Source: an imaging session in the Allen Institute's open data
# Sst cells in visual cortex respond to a familiar picture according to arousal and where the eye points

A mouse that had seen the same eight pictures in 31 earlier sessions sat through them again, for the first time with nothing to earn. Five somatostatin (Sst) interneurons in its primary visual cortex answered the pictures faintly for most of the hour, with occasional bursts of large responses. Which picture was on the screen predicted only 9% of their variation from flash to flash.

The bursts had two intertwined ingredients. Responses roughly tripled with arousal, although on a blank screen even sustained running left the cells quiet. Arousal also came with small eye movements, and a shift of about four degrees could turn a picture that a cell ignored into one of its best. The cells also kept a short memory: when the picture changed, they responded most to its second appearance.

## The circuit and the experiment

Other work has established the outline of this circuit. Sst cells in the upper cortical layers collect excitation from surrounding pyramidal neurons and return inhibition, largely onto pyramidal dendrites. They respond well to large patterns and contribute to surround suppression, in which one part of a scene weakens the response to another (Adesnik and colleagues, 2012). They and a second class of interneuron, the VIP cells, inhibit each other. VIP cells favour weak stimuli and Sst cells strong ones (Millman and colleagues, 2020).

The five cells here lay 275 µm deep, probably in lower layer 2/3, in a five-month-old male mouse. They carried the calcium indicator GCaMP6f and were imaged 31 times a second. Pictures flashed for 250 ms every 750 ms, and each was repeated at least ten times or so before another replaced it. The mouse had been trained to lick at such changes, but the spout was now withdrawn. The hour held 4,604 flashes, 356 changes and 200 omitted flashes. Five minutes of grey screen came before and after, followed by ten repeats of a 30-second film.

A response below means the rise in fluorescence after a flash, as a percentage of baseline. The baseline includes a large background, so ratios mean more than absolute sizes. Bracketed ranges are 95% intervals and describe this session only. The mouse moved its wheel during just 4% of flashes, but its pupil dilated abruptly about once a minute. "Quiet" means a pupil below its median diameter, and "aroused" means one more than 30% above it.

## Without a pattern to see, the cells stay quiet even during running

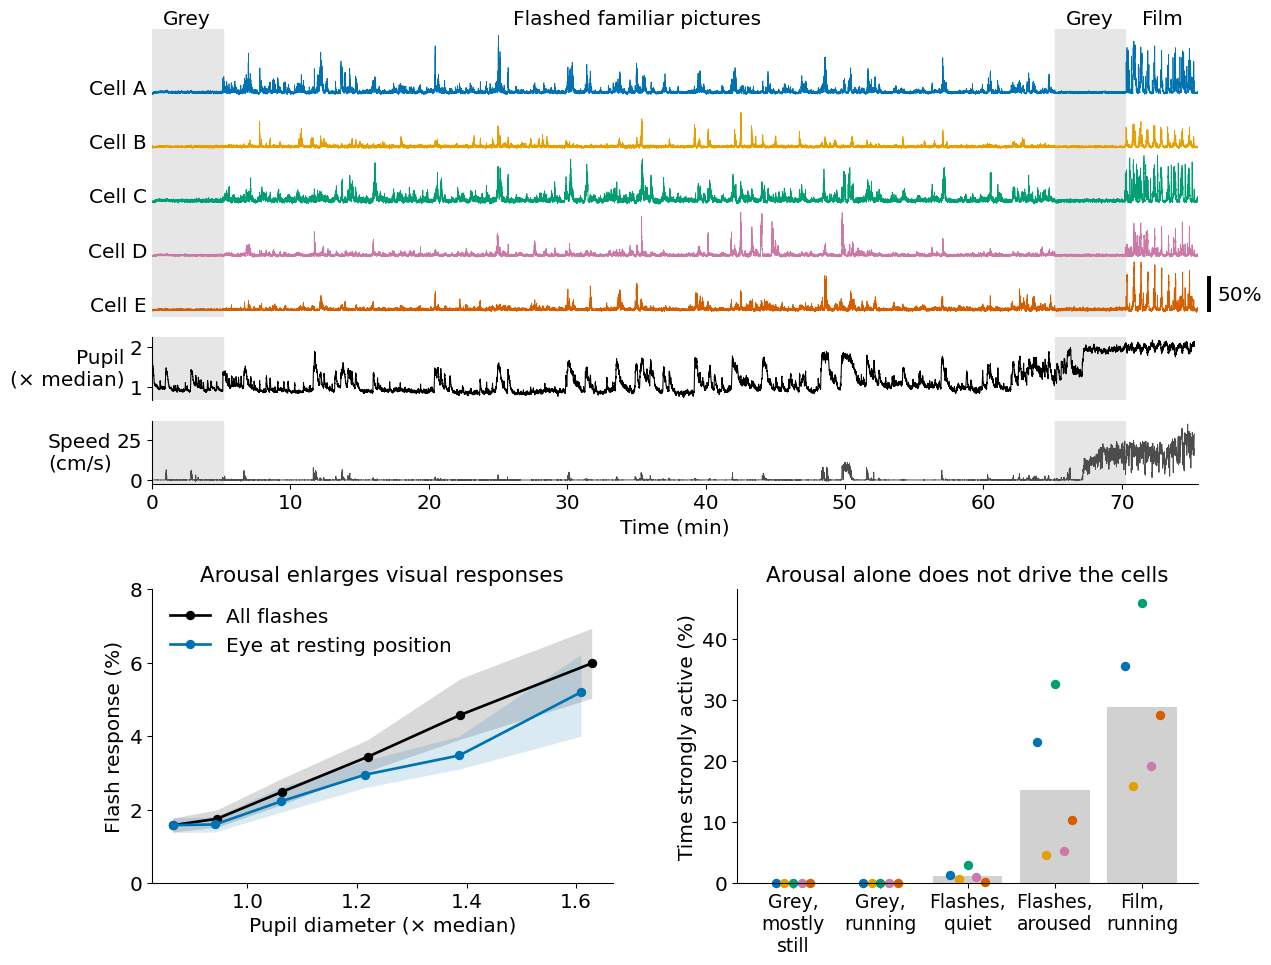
The traces show the whole session, with pupil and speed beneath. In ten minutes of grey screen, none of the five cells produced a detectable calcium event. During the pictures each produced three to nine a minute. Only large responses count as events, about 6% of all flash responses, so quiet need not mean silent.

The mouse supplied its own control. Two minutes into the second grey period, already aroused, it began to run, and it kept running to the end. For three minutes it averaged 15 cm/s with its pupil at 1.9 times the median, facing a blank screen. When the run began, the cells' fluorescence changed by between −0.1% and +0.6%. Then the film started, with speed and pupil much the same, and their mean fluorescence rose by 4–16% in the first minute. The cells were strongly active, meaning more than 10% above baseline, for none of the time on grey, 1% of the time during quiet viewing, 15% during aroused viewing and 29% during the film.

This is unexpected. In larger samples, running raised Sst activity on a grey screen as well as during patterns, and failed to do so only in darkness (Pakan and colleagues, 2016; Dipoppa and colleagues, 2018). These five cells, judged mainly on one long run, behaved on grey as others do in the dark. They may need patterned excitation from pyramidal neurons before arousal has much to amplify, or a modest change in steady firing may have escaped the indicator.

The small fluctuations that remained on grey were weakly shared, with a mean correlation of 0.10 between cells, diluted by imaging noise, compared with 0.28 for the unexplained part of their flash responses. The closest pair, about 50 µm apart, was the most correlated in both conditions (0.34 and 0.38). That hints at common local input, though signals this faint could also share an optical artefact.

## Arousal triples the response in a mouse that is sitting still

The average flash response grew steadily with the pupil, from 1.7% in the quiet state to 5.1% in the aroused state, a factor of 3.1 (2.6–3.7). Every cell took part, with factors from 2.0 to 4.0. Aroused responses also reached half their peak about 19 ms sooner (11–26 ms). With differences between pictures set aside, the cells' mean response correlated with pupil diameter at 0.48. Pupil records shifted in time never exceeded 0.15.

Locomotion was not needed, since the factor was 3.0 when the wheel was still. It was 2.6 (2.1–3.2) when the eye was near its horizontal resting position, and 2.2 when both conditions held. The pupil also shifted vertically by about 1.5 degrees as it dilated, but the factor was still 2.0 (1.7–2.4) with that restricted too. Nor was the effect borrowed from the surrounding glow of labelled fibres. That glow grew only 1.8-fold, and removing it strengthened the effect in the cell bodies.

A well-known scheme holds that arousal excites VIP cells, which silence Sst cells and release pyramidal neurons. These five cells did the opposite of what that scheme alone predicts, as Sst cells do when running mice view large stimuli (Dipoppa and colleagues, 2018). This session shows the same enhancement without running. Pupil dilation tracks noradrenergic and cholinergic activity in cortex (Reimer and colleagues, 2016), and those transmitters could strengthen the pyramidal drive or make Sst cells more excitable.

Two things may inflate the factor. The indicator exaggerates high firing rates, and a wider pupil admits more light. Light is unlikely to be the whole explanation: at the same moderate diameter, responses averaged 3.8% while the pupil was opening and 2.7% while it was closing. That difference vanished at the widest diameters.

## A few degrees of eye position change which picture a cell prefers

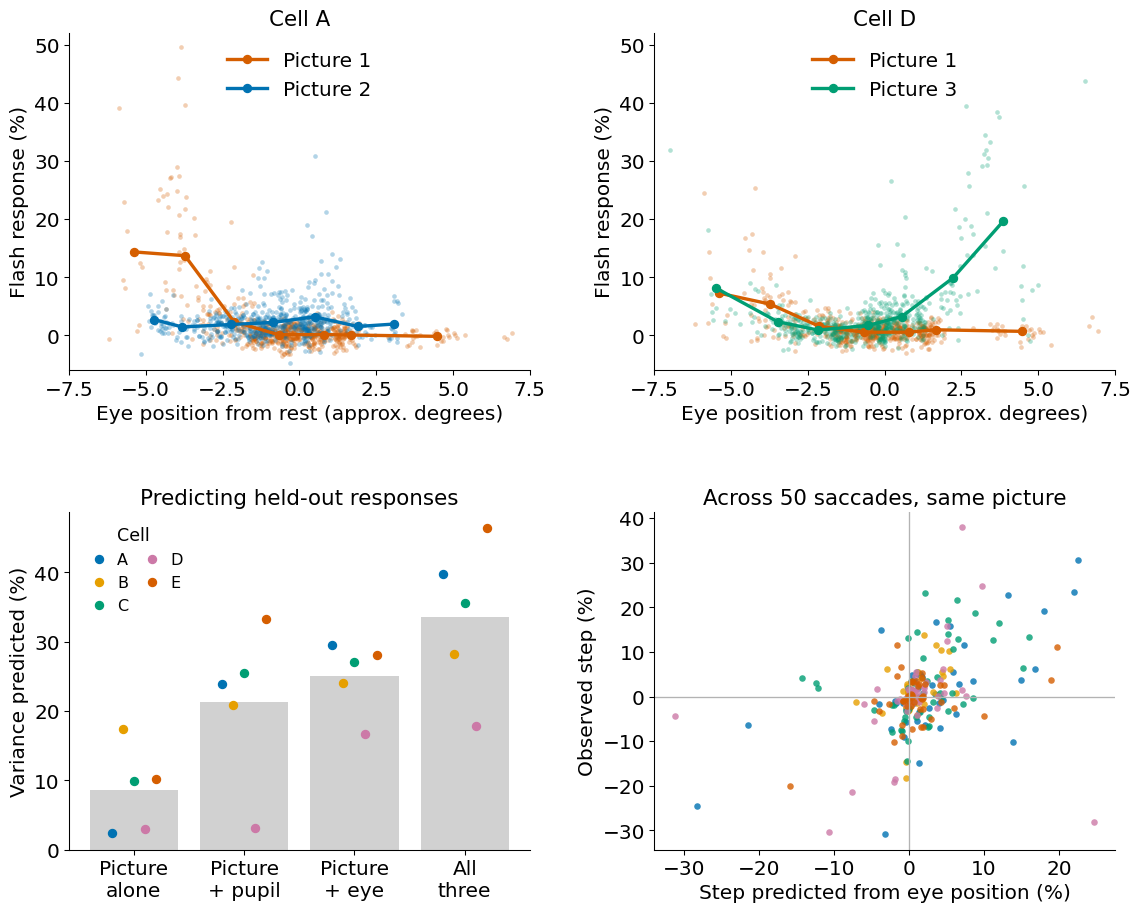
The mouse made 83 saccades during the pictures, none while its pupil was below the median. They measured about five degrees, on an approximate scale derived from the size of the eye. Three quarters went in the same direction. After those, the eye crept back slowly, covering half the distance in about 20 seconds. An episode of arousal therefore often left the pictures displaced on the retina for dozens of flashes.

The upper panels show two striking cases, chosen after the fact. With the eye at rest, cell A all but ignored one picture, responding by 0.3%. With the eye more than 3.5 degrees to one side, it responded by 17%, averaged over 44 flashes in seven separate runs of that picture. Dilation alone did not do this: among flashes with an enlarged pupil, the response was 0.8% near rest and 15% with the eye displaced. The same displacement left its response to a second picture about the same. Cell D was recruited by the first picture in that direction too, but a third picture drove it best with the eye turned the opposite way, rising from 2.3% to 16%.

The effect held with all pictures pooled, in minutes of the session set aside for testing. Picture identity predicted 9% of response variance. Adding the pupil raised this to 21%, adding horizontal eye position instead raised it to 25%, and the three together reached 34%. Vertical eye position could replace the pupil and also reach 34%, so the shares of gaze and arousal cannot be cleanly divided. Every cell gained from eye position. The gain was specific to each picture, because a single effect of eye position common to all pictures reached only 23% alongside the pupil. Running speed and movement of the brain added a further point at most.

Saccades gave a sharper test. Fifty fell within a run of one picture, so the screen stayed the same while its image moved on the retina. Where a clear increase was predicted from the rest of the session, responses rose by 5.6 percentage points on average. Where a clear decrease was predicted, they fell by 6.0, even though the pupil was usually widening. Predicted and observed steps correlated at 0.44, above every shuffled pairing. Some individual steps went the wrong way, and two thirds of the overall variance remains unexplained.

The simplest mechanism is that a shift brings different edges and textures into the receptive fields of the pyramidal neurons feeding each cell. A firing threshold would then turn a modest change of input into a large change of output. Sst cells are usually described as broad poolers, and these were broad in one sense: 39 of the 40 pairings of cell and picture gave a measurable response. Responses above 10% nevertheless favoured particular pictures in particular places, though about 40% of them came with the eye near rest. Receptive fields were not mapped, so this account is an inference. Eye position also does not explain every change of preference, since cell A ranked the pictures differently in quiet and dilated states even with the eye near rest.

## The second flash of a new picture is the strongest

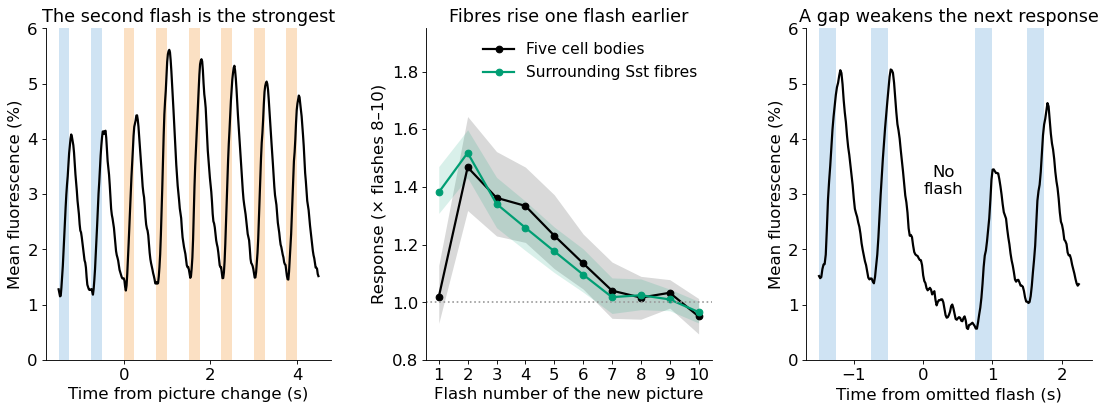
An adapting neuron should respond most when a picture first replaces another. These cells responded by 2.4% to the first flash, 3.5% to the second, 3.2% to the third and 2.4% again by the eighth to tenth. The second response exceeded the first by 44% (33–57%). The increase appeared in all five cells, ranging from 28% to 88%, and for all eight pictures. It was present in both quiet and aroused states. At the moment of change, which the mouse had been trained to report, the cells responded no more than they did to a well-repeated picture.

A change did widen the pupil, but by only about 1% at the second flash. When pupil, eye and wheel all held steady, the second response was still 24% larger (9–42%). Leftover calcium might also make the indicator more sensitive to a second flash. However, when the outgoing picture had driven a cell well, the first flash began on more leftover calcium than the second, and the second still won by 22%. After a weak outgoing picture it won by 52%. Some of the effect therefore carries over from any recent activity, perhaps within the indicator itself, and some appears to need the same picture twice.

Omissions point the same way. The cells produced no detectable events in any of the 200 gaps, consistent with the wider dataset, in which images recruit Sst cells and omissions recruit VIP cells (Najafi and colleagues, 2025). The extra rest did not refresh them. Their next response was 18% smaller than its neighbours (4–28%), or 25% smaller after allowing for the decay of earlier signals.

The surrounding glow behaved differently at a change. It comes from Sst axons, dendrites and out-of-focus cells, and it was already 38% above its late level on the first flash, gaining only 10% more on the second. The delay is therefore much stronger in these five cell bodies than in the Sst tissue around them. Sst cells are known to be mixed in this respect: Heintz and colleagues (2022) found that about a third sensitise during sustained stimulation while the rest weaken.

Pyramidal synapses onto Sst cells strengthen with repeated use, which could produce the early rise, while adaptation of the pyramidal neurons could produce the later fall. That facilitation is usually measured over intervals shorter than the half-second gap here. An alternative is that VIP cells, engaged by a change or a gap, hold Sst cells back for one flash. This recording cannot separate the two.

## The picture sets the timing more than the cell does

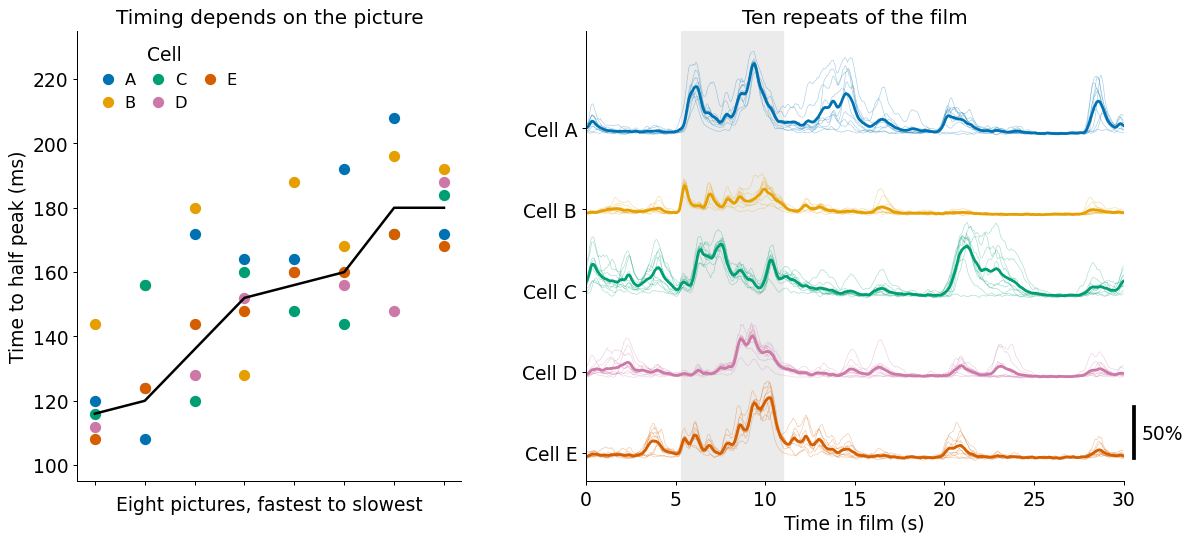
The cells began responding 76–100 ms after a flash, reached half their peak at 144–176 ms and peaked near 300 ms. These times include the lag of the indicator.

The five tended to be early or late together. Their combined half-peak time ranged from 116 ms for the fastest picture to 180 ms for the slowest, and a picture's time usually repeated within 8 ms in separate halves of the data. Picture identity accounted for 59% of the variation in timing and cell identity for 12%. Cell B trailed the rest by about 30 ms on average, but no cell consistently led. Faster pictures were not simply stronger, and one of the two slowest gave the largest mean response.

The timing is probably inherited from shared input, with some pictures building up pyramidal activity faster than others. If so, dendritic inhibition can build up some 60 ms later for one scene than for another.

## A film drives the cells reliably and partly together

The film, on the right of the same figure, produced average peaks of 28–69%. Each cell's time course correlated at 0.67–0.88 between repeats, whereas time-shifted repeats reached at most 0.26. The busiest passage, under six seconds long and shaded in the figure, held 48% of the activity in 19% of the time, against about 30% expected from independent cells. It recruited all five, although their peaks lay up to five seconds apart. Outside it, cells A and C each had prominent episodes of their own.

The shared passage was probably not a surge of arousal, since the pupil was slightly smaller then and running only slightly faster. A scene that excites much of the local pyramidal population would be expected to recruit Sst cells together in this way. The film's advantage over the pictures cannot be credited to motion or novelty, however, because the mouse ran throughout it with a wide pupil and a displaced eye.

## Quiet responses fade over the hour, but arousal still recruits the cells

With the mouse quiet and its eye at rest, the mean response fell from 1.9% in the first quarter of an hour to 0.9% in the last, a loss of 55% (45–67%). Responses with a moderately dilated pupil also ended about 40% lower. Fully aroused responses at the same eye position measured 3.2% and then 4.2%, but the early figure rests on only 22 flashes, too few to exclude a loss of 30%.

The focus probably drifted, as some cells dimmed and one brightened about threefold against its background. Drift is unlikely to be the whole cause. The brightening cell also lost 28% of its quiet response, the surrounding glow lost 44%, and the film drove all five strongly afterwards.

Over days, familiarity is known to increase Sst activity in layer 4 of visual cortex (Hayden and colleagues, 2021). Within this hour, with pictures already well learned, the trend ran the other way. One guess is that the pyramidal input habituates during unrewarded viewing and strong arousal overrides the habituation. Deepening drowsiness that the pupil fails to register would look similar.

## What this suggests about the circuit

These are five cells in one mouse, probably among the more active in the field, and neither their inputs nor their targets were recorded. Within those limits, they behave like feedback inhibition that follows the visual drive to their patch of cortex. Their responses are large only with a pattern, grow with arousal, and build over two flashes before adapting. If their calcium reflects their output, nearby pyramidal dendrites receive the most inhibition from them when the animal is alert and a well-placed picture has just repeated. Because this mouse moved its eyes when it roused, many bursts combined a change in the state of the cortex with a change in what the cortex was seeing.

